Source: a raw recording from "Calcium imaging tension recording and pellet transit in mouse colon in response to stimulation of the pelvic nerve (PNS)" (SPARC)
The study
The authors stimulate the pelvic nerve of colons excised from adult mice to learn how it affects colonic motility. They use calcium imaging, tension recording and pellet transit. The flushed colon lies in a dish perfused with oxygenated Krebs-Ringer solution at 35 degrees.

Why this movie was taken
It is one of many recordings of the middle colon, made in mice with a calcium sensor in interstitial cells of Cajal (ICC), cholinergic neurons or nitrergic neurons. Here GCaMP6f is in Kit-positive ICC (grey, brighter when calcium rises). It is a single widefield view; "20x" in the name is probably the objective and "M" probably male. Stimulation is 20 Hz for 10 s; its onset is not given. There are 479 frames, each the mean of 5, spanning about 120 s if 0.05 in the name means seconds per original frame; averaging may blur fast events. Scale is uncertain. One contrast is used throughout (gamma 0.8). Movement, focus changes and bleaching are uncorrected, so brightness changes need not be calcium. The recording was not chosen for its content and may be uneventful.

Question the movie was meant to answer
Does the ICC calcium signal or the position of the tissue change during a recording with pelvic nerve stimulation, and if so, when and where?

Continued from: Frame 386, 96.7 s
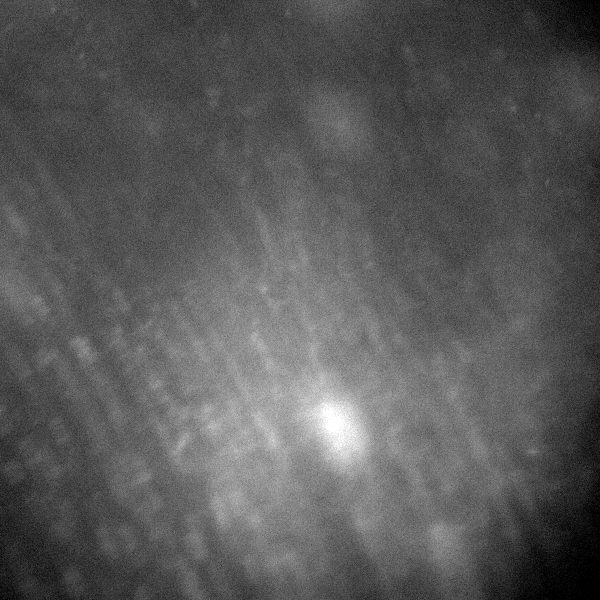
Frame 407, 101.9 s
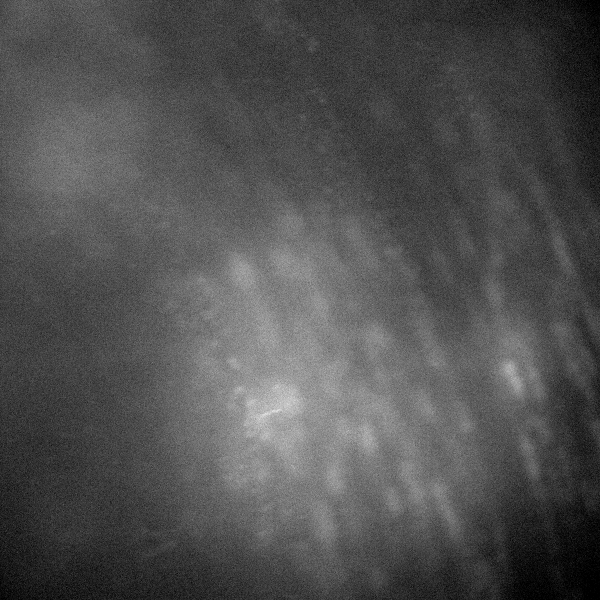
The ICC probably send another calcium wave from left to right just after the wall completes a rightward slide. The rounded patch is carried right and slightly up until about 99.4 s, pauses, and starts back by 101.9 s. During the pause, thin lower-left processes appear at 99.4 s, brighter central rows follow at 100.2 s, and the activity lies right of centre by 100.9 s. By 101.9 s separate cell bodies are bright out to the far right, while the left rows have vanished. The bright band advances across the tissue by about a quarter of the field between 100.2 and 101.7 s, as the wall is starting back the other way, so the slide cannot explain this spread. Rows that light almost together across the view at 96.7 to 97.4 s belong to the preceding wave, which keeps the 3 to 4 s rhythm.

The zone of sharpest focus also travels rightward, with blurred cells behind it and compact grains sharpening near the centre, so rocking of the wall adds to the sequence. The broad light over each region rises in the same left-to-right order, however, which loss of focus alone should not produce. The patch dims as it leaves the broad central glow, so its loss need not mean falling calcium. Nerve involvement remains unshown.

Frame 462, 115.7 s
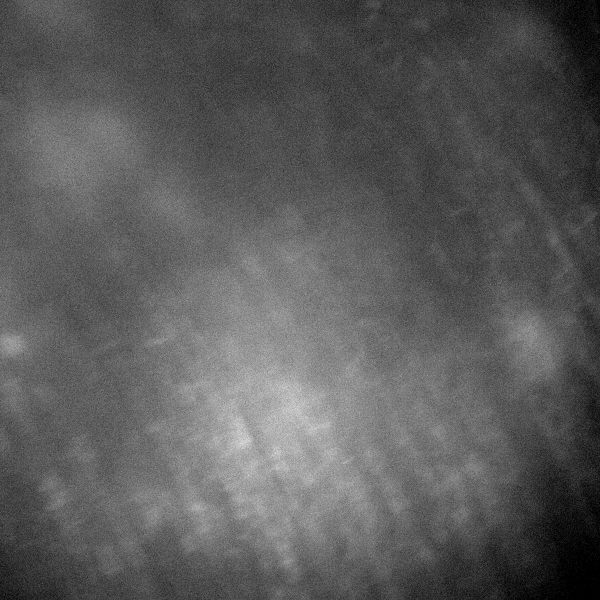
The ICC probably fire several calcium waves while the muscle carries the colon wall through one slow pull-and-return cycle. The rounded patch slides left, fastest before 104.2 s, rests from 106.4 to 111.2 s, then returns rightward and slightly up to near its 101.9 s position. The lower patch keeps nearly the same spacing until 111.2 s, so this region seems mostly carried by force from elsewhere.

The earlier wave ends on the far right at about 103 s. Left rows light at 104 to 105.5 s as the wall slides. During the rest, two waves then cross from right to left. Far-right processes light at 106.4 s, right-hand and central cells by 107.4 s, spindle-shaped bodies in the centre and left at 108 to 109 s, and all fade by 110 s. The same right-hand rows light again at 110.8 s and the left follows by about 112.5 s. The wall hardly moves during the first of these, and broad regional light rises in the same order, so this is among the clearest evidence for calcium waves; direction has again switched within a few seconds.

In sharp focus the right-hand rows form a network with side branches at both 106.9 and 111.2 s, suiting cell-to-cell coupling.

At 115.7 s the cell beside the patch is no longer distinct, but the tissue is blurred, so calcium need not have fallen. Short fibres crossing the rows again suggest a second layer. Nerve involvement remains unshown.

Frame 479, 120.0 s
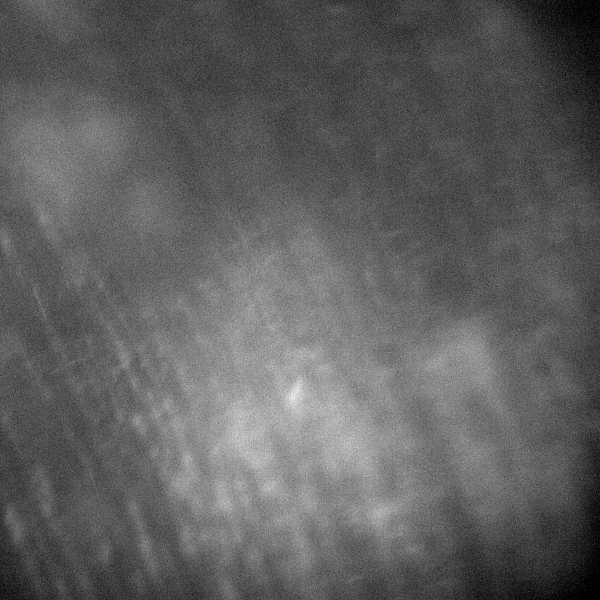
The ICC probably fire one more calcium wave as the wall finishes its return, and another may be starting as the recording ends. Rows across the whole view brighten almost together from 116.0 s, about 4.5 s after the last wave, and by 116.5 s spindle-shaped bodies and long processes are bright from the upper left through the centre. Lower-left rows fade by 117.2 s, and by 118.0 s mainly an oblique group above the centre remains, with a few cells farther right. Because the onset is nearly simultaneous, this wave shows no clear direction. The tissue shifts little meanwhile, but the sharpening grains mean focus is moving to their depth, so focus loss contributes to the fading.

The muscle then probably pulls the wall again: the marker turns near 118 s and accelerates left and down, leaving the view by 120.0 s. Blur hides the ICC at 119.2 s; left rows reappear at 120.0 s, about 3.5 s after the last wave, though tilt could reveal them too.

Across the recording the wall moves repeatedly and ICC waves recur about every 3 to 5 s, both before and well after 30 s. If the train came then, as in the published protocol, the rhythm does not depend on stimulation, while the large excursion that began at 31 s may have been evoked by it. Without a stimulus mark or an unstimulated recording, that remains an inference.

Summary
Mouse colon ICC form electrically coupled networks. In other work, their calcium signals activate ANO1 chloride channels, and the resulting depolarization spreads to smooth muscle, while enteric motor neurons raise or lower ICC activity; submucosal ICC send calcium waves about 15 times a minute (PMC7806270). Here, Kit-driven GCaMP6f shows spindle-shaped ICC in long parallel rows, clearest at 92.4 and 107 s. Rows brighten in sequence every 3 to 5 s. The waves run left to right for the first 28 s and still do at 60 to 83 s. They run right to left at 85.6 to 90.1, 91.6 to 92.4, 106.4 to 109 and 110.8 to 112.5 s, with a left-to-right pass between at 99.4 to 101.9 s. Followed relative to the moving tissue, the bright band crosses the wall, and light averaged over whole regions rises in the same order, as a calcium rise would produce and loss of focus would not. Tilt through focus still shapes which cells look sharp.

The wall slides repeatedly. A rapid pull and rebound from 30.8 to 36 s and a jerk at 41.2 s lead into the largest excursion, most of a field width between 44.7 and 58 s, and the wall returns by about 69 s. Slower cycles follow at 96 to 118 s. At 90.1 s the same grains and glowing patch lie close to their 0.0 s positions, as expected if muscle pulls on elastic tissue that recoils. Most displacement seems transmitted from elsewhere, with possible modest local shortening by 63.8 s.

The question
The movie answers this largely. Tissue position clearly changes, repeatedly and across the whole view: 3.5 to 10.3, 16 to 24, 30.8 to 36, 41.2 to 69, 96 to 118 and 118 to 120 s show it best. The ICC calcium signal very probably changes too, in row-by-row waves. The strongest evidence comes when the wall is nearly still, at 71.5 to 74, 85.9 to 90.1 and 106.4 to 110 s. No lasting rise or fall in ICC calcium can be separated from movement, focus or bleaching. Whether the pelvic nerve caused anything is not proven, because this file does not give the onset. A published study using the same train gave it 30 s into 2-minute videos and saw middle-colon contractions of about 40 s (PMC11937701). Five other recordings of this dataset also begin unusually large displacements at about 31 to 36 s. The excursion from 31 to 69 s is therefore probably nerve-evoked. The ICC waves of the first 30 s are then spontaneous.

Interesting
1. The ICC waves reverse direction. They run left to right early and again at 60 to 83 s, but after 85 s most directed passes run right to left. The dominant pacemaker site may shift, possibly as an after-effect of the contraction. Confidence is moderate to high for the reversal, low for the cause. Repeated trials with and without stimulation over a wider field, with the muscle paralysed and then tetrodotoxin added, would test it.

2. The ICC rhythm and wall movement do not match one to one: waves cross a nearly still wall at 85.9 to 90.1 and 106.4 to 110 s, while the largest excursion follows the likely stimulus time. Between about 46 and 57 s, near its peak, no clear ICC transient is seen. Nitrergic inhibition could silence the cells, but the view had moved to other tissue and depth, and in two other Kit recordings of this dataset the roughly 4 s rhythm continued through the same period. Confidence is moderate for the mismatch, low for inhibition. Simultaneous tension and calcium recording with a logged stimulus, with and without nitric oxide synthase block, atropine or tetrodotoxin, would test it.

3. Fibres crossing the rows at 6.5, 44.4, 50 and 53.7 s, and side branches linking the rows at 92.4, 106.9 and 111.2 s, suggest labelled cells at more than one depth, perhaps submucosal or myenteric as well as intramuscular ICC. Confidence is moderate for layers, low for identity. Confocal stacks with Kit, ANO1 and neuronal staining, then depth-resolved calcium imaging, would test it.

